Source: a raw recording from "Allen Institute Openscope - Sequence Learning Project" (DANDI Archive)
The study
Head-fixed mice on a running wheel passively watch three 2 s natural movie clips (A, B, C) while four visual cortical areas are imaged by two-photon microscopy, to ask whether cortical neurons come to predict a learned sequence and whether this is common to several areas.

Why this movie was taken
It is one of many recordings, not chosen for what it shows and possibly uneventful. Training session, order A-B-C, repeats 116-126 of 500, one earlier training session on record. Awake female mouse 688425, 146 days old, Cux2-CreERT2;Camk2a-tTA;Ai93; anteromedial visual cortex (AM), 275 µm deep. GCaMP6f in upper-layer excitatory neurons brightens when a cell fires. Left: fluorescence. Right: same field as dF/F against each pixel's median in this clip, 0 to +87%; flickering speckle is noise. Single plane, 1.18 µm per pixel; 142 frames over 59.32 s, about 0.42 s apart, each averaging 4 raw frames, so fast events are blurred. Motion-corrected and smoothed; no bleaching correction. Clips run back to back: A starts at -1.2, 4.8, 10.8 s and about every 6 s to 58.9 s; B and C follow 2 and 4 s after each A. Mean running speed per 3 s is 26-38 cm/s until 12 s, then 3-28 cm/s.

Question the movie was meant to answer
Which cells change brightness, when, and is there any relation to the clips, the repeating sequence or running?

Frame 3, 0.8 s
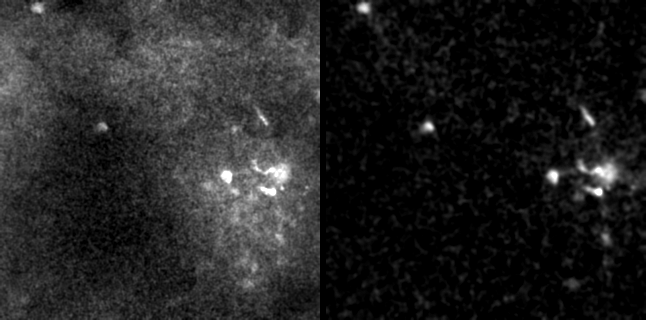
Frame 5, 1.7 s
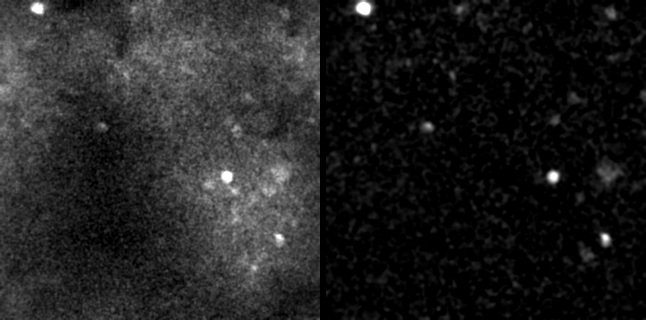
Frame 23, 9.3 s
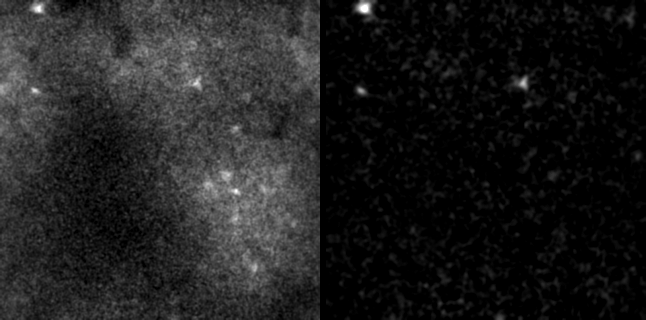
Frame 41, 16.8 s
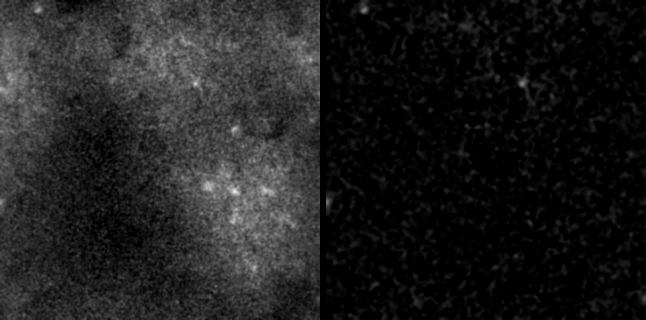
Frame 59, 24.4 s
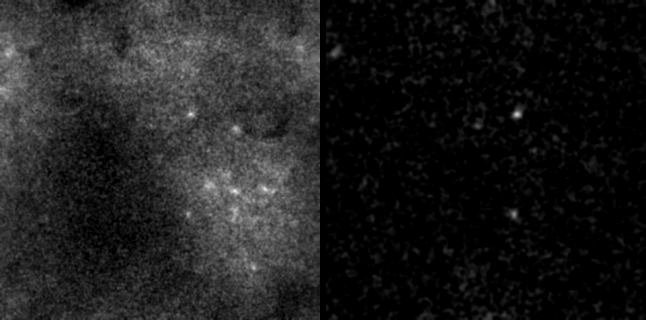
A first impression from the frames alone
A soma and its apparent dendritic field fire together in late A, but the soma fires without that field in mid-B. Seen: at 0.8 s, around the end of A, the soma, several thin processes and the haze are bright. At 6.7 s, the same phase one cycle later, the soma, the haze and a small body are raised again, and a faint line seems to run from soma to haze. At 32.0 s, about 1.2 s into B, the soma is again very bright but the haze and processes stay flat. The somata nearby look unchanged. Known: somatic spikes can back-propagate into dendrites, and dendrites can also fire local branch-restricted spikes. Inference: if the haze belonged to this neuron and simply followed its spikes, it should have lit at 32.0 s. Either input in late A drives a dendritic event on that branch and mid-B input reaches the soma by another route, or the processes belong to a second neuron that shared input only in the first two cycles. The notes record the soma's return but not the missing dendritic partner.

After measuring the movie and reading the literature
Two neighbouring neurons mistaken for one branching cell
A bright nerve cell seemed to fire with its branches twice and without them once, but another recording of the same spot shows the branches and a blurred glow beside them lighting up while that cell is silent, so they most likely belong to a neighbouring cell.

Two tests this claim needs could not be run: tracing the processes to a cell body, and confirming by structure that the same cells were matched across days. The verdict rests on timing and shape.

The first reader saw a soma light with thin processes and a haze at 0.8 s and 6.7 s, then without them at 32.0 s. That is correct: the haze joined 2 of 3 soma bouts, and in the third averaged -6 ± 14 raw units against +948 and +302. I found no sign of an image or focus shift. Display clipping hides the soma's true peak heights.

What is not supported is that the processes are that soma's dendrites. Even within the second bout the soma is saturated while the haze is near baseline. The decisive case is one large event in a recording from the previous day: the haze and the same processes flared to 34 SD while the soma was at rest. Over three clips the haze stayed below 3 SD in 16 of 24 soma bouts. Joint regression shows two different footprints in both other movies, with almost no overlap, though that method itself discourages overlap. I infer a second, out-of-focus neuron, about 93% likely. A ghost from another plane is possible, but would also be another cell.

Results against full independence: the traces correlate in 2 of 3 clips (r 0.55 and 0.48, p 0.007 each), and in rec_16015288 all 3 haze events overlap soma bouts. Event-level tests are not significant (p 0.06, 0.94, 0.25). Shared input between two cells would fit; its cause is untested. Both cells also rise more with the grey screen in one clip, a post hoc result on five trials.

Did the soma's own neurites light in mid-B? Probably, on one frame. A mask from the previous day gives z 3.8 (p 0.004 against shifted masks), but a mask from the third recording gives only 1.6.

Late-A drive is unsupported: phase locking is not significant in either training movie, with few events.

Could processing have made it? Averaging four frames blurs onset order, and single-plane imaging superimposes two cells, which is how they came to look like one. It does not explain the dissociation, which repeats. The 59 s excerpts limit event counts.

The reader's second alternative, another neuron, stands; the title does not. The record shows nothing on this, and no source paper was found. The nearest paper opened, PMC6974354, already warns of this pitfall. Nothing general is left as new, and it scores low.

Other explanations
1. Branch-restricted dendritic event of the same neuron, about 5%. For: coincidence in 2 of 3 bouts here, 3 of 3 haze events in rec_16015288, and positive correlation in 2 of 3 clips. Against: haze and processes fire strongly with the soma flat in rec_16015304, and the soma has a different footprint in both other movies. A dendritic event that never reaches the soma cannot be formally excluded without tracing.
2. Focus, motion, bleaching or display artefact at 32 s, under 1%. Shift and image-correlation checks are normal and the dissociation repeats. Clipping affects soma amplitude, not the haze.
3. Failed back-propagation in a weaker bout, about 1%. For: fewer saturated pixels at 32 s. Against: a saturated soma without comparable haze at frames 16 and 19-20.
4. Ghost of the haze from another simultaneously imaged plane: not excluded, but it would still be another cell.
5. Two cells with shared input: compatible with the best explanation, and with the correlations in 2 of 3 clips.

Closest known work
Nearest opened: PMC6974354 (Francioni 2019; passages), which warns that dendrites or axons of other labelled neurons, and movement, can look like local dendritic signals. Same pitfall; differs in layer 5, V1, sparse label, apical tuft.
PMC8815790 (TUnCaT; passages): false transients from neighbouring cells and dendrites; differs in treating soma traces and algorithms.
PMC6664352 (review; passages): back-propagating spikes and basal-dendrite calcium correlated with firing.
Not opened, abstracts only: PMC10192216, PMC12094227.
Left as new: nothing general, only one more example of the pitfall.

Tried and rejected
- Clip-phase locking of the soma: main strength 0.81, p 0.09 (4 rise groups); rec_16015304 0.30, p 0.34; haze p 0.25 and 0.54. 'Late A' drive not supported, but power is low.
- Depth shift or motion at 32 s: not found.
- Running as a needed condition: the soma has 11 bouts in rec_16015304 with recorded speed 0 (metadata). Note that the soma-haze correlation appears only in the two clips with running; not tested further.
- P1 (271,192) as a marker of the haze arbor: rejected, as it also rises alone at frames 36-37 and 87-88.
- Strict event coincidence in a check counted rec_16015288 as 1 of 2; a broader definition in a check gives 3 of 3. Both are reported.
- 500-repeat regression on raw frames: not possible with 59 s clips.

